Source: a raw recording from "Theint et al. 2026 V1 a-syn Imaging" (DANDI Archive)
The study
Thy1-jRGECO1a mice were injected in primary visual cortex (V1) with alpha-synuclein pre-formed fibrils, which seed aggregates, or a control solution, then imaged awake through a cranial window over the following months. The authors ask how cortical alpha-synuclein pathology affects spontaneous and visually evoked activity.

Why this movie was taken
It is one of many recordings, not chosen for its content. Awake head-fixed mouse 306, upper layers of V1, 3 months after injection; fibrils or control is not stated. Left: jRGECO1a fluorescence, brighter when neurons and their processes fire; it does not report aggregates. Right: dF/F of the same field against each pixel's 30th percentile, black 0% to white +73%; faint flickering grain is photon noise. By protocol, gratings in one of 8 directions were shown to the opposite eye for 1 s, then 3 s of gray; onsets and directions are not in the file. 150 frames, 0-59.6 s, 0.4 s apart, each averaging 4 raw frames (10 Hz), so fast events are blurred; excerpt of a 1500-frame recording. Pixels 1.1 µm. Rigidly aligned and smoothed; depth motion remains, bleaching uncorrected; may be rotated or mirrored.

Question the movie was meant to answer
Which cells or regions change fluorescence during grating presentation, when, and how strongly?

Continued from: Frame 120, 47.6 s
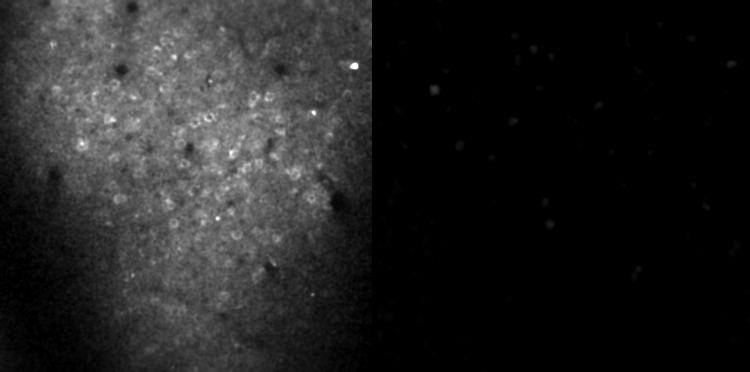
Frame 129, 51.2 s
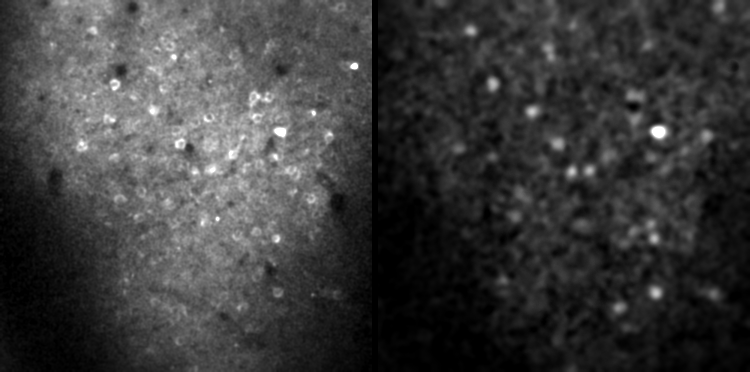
V1 climbs out of its trough, responds to a probable grating and then builds into a broad, shared rise. At 48.0 s central cells and the upper neuropil rise modestly. The flash at 48.4–48.8 s then lifts the lower tissue and margin in proportion, which explains the change of gradient better than tilt. In that window the opposite-side cell and one vessel-side soma of the 36.8 s ensemble fire again, at about +45–55%, with a soma at the lower vessel and others.

By 50.0 s two somata on the vessel-side flank near the top of the range. The outer one passes +100% at 50.4 s and is well down by 51.2 s with its ring still in place, a convincing transient from a probable spike burst. It peaked at the same point in the cycle at 10.4, 22.4 and 30.8 s, soon after the flash, and may respond to grating offset or with a delay. Its neighbour fades at 50.4 s and tops the range again at 51.2 s, fast but within the kinetics of jRGECO1a in Thy1 mice (PMC6181368), so it probably fired twice.

An upper soma beside a vessel stays active from 50.4 s. By 51.2 s neuropil and about ten separated cells are raised, suggesting shared input nearly 2 s after the light ended, though a bright-dark pattern at the upper ring cluster betrays slight displacement.

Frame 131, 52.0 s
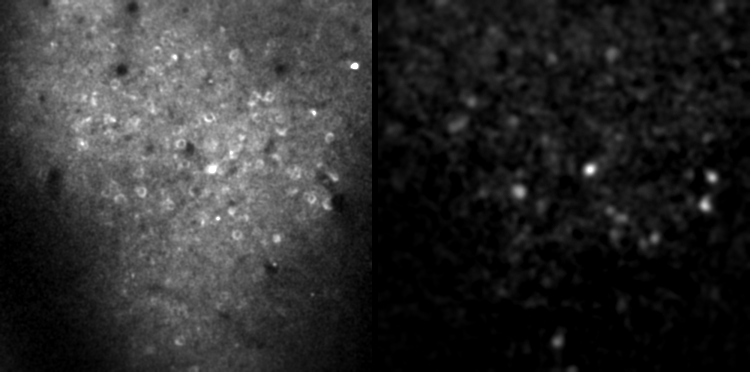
V1's broad, shared rise collapses within 0.8 s into sparse, staggered firing. Neuropil is already lower at 51.6 s and has fallen to a low level by 52.0 s, with the lower tissue falling furthest.

The vessel-side soma that topped the range at 51.2 s dims stepwise toward baseline, leaving a faint ring in place. Calcium clearance fits, since jRGECO1a signals halve well within one frame in Thy1 mice (PMC6181368); the slower fall suggests some continued firing. In the central pair, one cell holds high and strengthens slightly over three frames while its neighbour fades, so it probably kept spiking. A soma nearer the labelled margin brightens at 51.6 s where a faint ring already lay, so it probably fired too.

Two bright bodies stand out at the large vessel's edge at 52.0 s. One lies where a flank soma stayed active at 42.4–44.4 s, and the resting texture has not changed, so these are more likely firing cells than arrivals in the plane.

All of this falls in the gray period before the next flash is due, so these differing time courses are not direct responses to grating onset.

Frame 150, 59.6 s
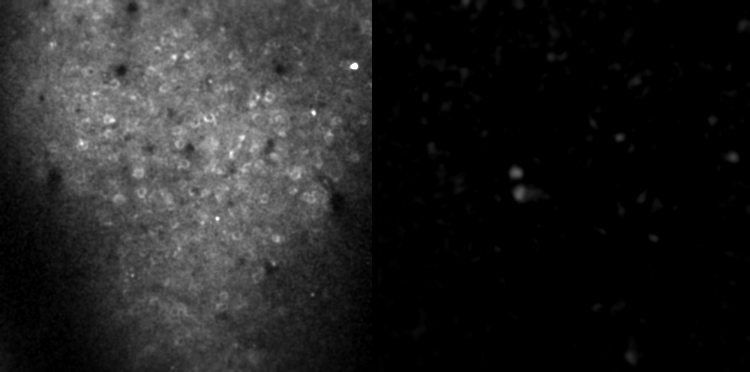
V1 meets two more probable gratings with little response, fires scattered bursts in the gray periods, and ends sparse. By 53.2 s the bright central soma and the two bodies at the large vessel's edge are gone, as calcium clearance would produce. The flash at 52.4–52.8 s raises lower tissue and margin in proportion, but a lower soma at about +50% is real firing; it also fired in the 32.8 s flash, a sign of repeated visual drive.

At 54.4 s about a dozen separated somata brighten with patchy neuropil, consistent with shared input, but a bright-dark pair at a constant bright spot betrays displacement. Flank somata follow in turn, one reaching the top of the range at 55.6 s. The flash at 56.4–56.8 s recruits hardly any visible cell. Almost the whole field falls below baseline at 58.0 s, at the same point in the cycle as the troughs at 6.0, 18.0 and 46.0 s, and neuropil then rises broadly again at 59.2 s.

By 59.6 s two neighbouring cells stand out from a field mostly below baseline. One was raised at 56.0 s, the other at 52.0 s, suggesting repeated firing. The screen flashes kept their 4.0 s rhythm throughout, so grating-window firing can be told apart from gray-period activity, but nothing here shows an effect of pathology.

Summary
In V1, spikes admit calcium into pyramidal cells. jRGECO1a then brightens, and it dims as calcium is cleared. Somata report individual cells' firing, while neuropil pools many dendrites and axons. The poorly labelled margin, which holds little indicator, flashed for just under a second every 4.0 s, peaking at 0.8, 4.8, 8.8 s and so on through all 15 cycles to 56.8 s. This is probably stray light from the stimulus screen, and it marks the grating windows that the file omits. Selected somata fired in those windows, most strongly at 4.8, 16.8, 20.8, 28.8 and 36.8 s.

Other shared rises came in the gray periods, notably near 3.6, 11.2, 14.8, 22.4, 27.2, 46.4 and 51.2 s. Most collapsed within about a second, leaving cells active in staggered order. Field-wide troughs came between, the deepest at 6.0, 18.0, 26.4 and 58.0 s. Movement smeared the view at 12.8–13.6 s and slightly disturbed it at 36.8–38.0 s; elsewhere the resting texture stayed in place, so most appearing and fading cells were probably firing rather than crossing the plane.

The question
Much of it can be answered if the flashes mark the gratings. About 23 of 159 cells brightened consistently in those windows, where chance predicts one or two; black-screen recordings, including one of this mouse, showed few or none and no comparable 4 s rhythm in the margin. Most lay in central and lower tissue. One ensemble, a lower soma near the labelled margin, two somata near the lateral vessel and an upper one with a process, rose together at 4.8, 16.8 and 36.8 s and in part at 24.8, 28.8 and 48.8 s, by roughly 40–140%. A different lower soma led at 20.8 s. With stray light subtracted, lower neuropil rose by about 6% on average during the flash, while upper tissue showed no net rise then but peaked at about 4% nearly 2 s after the light ended.

Recurring subsets fit orientation or direction tuning, but directions are unknown, so preference cannot be assessed. Arousal and spontaneous firing may explain many gray-period events. No effect of pathology can be judged without knowing the treatment or comparing animals.

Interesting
A soma near the lateral vessel peaked soon after the flash rather than during it (10.4, 22.4, 30.8 and 50.4 s). It could respond to grating offset, respond late, or follow a network rebound. The timing is well supported in this cell, its cause is not. Gratings of different durations, with recorded onsets, would separate these.

A few compact bright spots persist from 0.0 to 59.6 s. jRGECO1a is known to accumulate in lysosomes in neurons (PMC4846379), including in Thy1 lines (PMC6181368), which is a likely explanation; lipofuscin or vertically running processes are others. Persistence is clear, identity uncertain. A z-stack, emission spectra and post-mortem staining for lysosomes and phosphorylated alpha-synuclein would distinguish these.

Most of the field repeatedly fell together while rings stayed sharp, and several of the deepest troughs (6.0, 18.0, 46.0 and 58.0 s) came at the same point in the cycle, soon after the flash. They could combine reduced shared input with blood-volume or motion effects; being below a 30th-percentile baseline is not itself silencing. The falls are clear, their cause unknown. Pupil, running and a calcium-insensitive reference fluorophore, recorded together, would separate them.

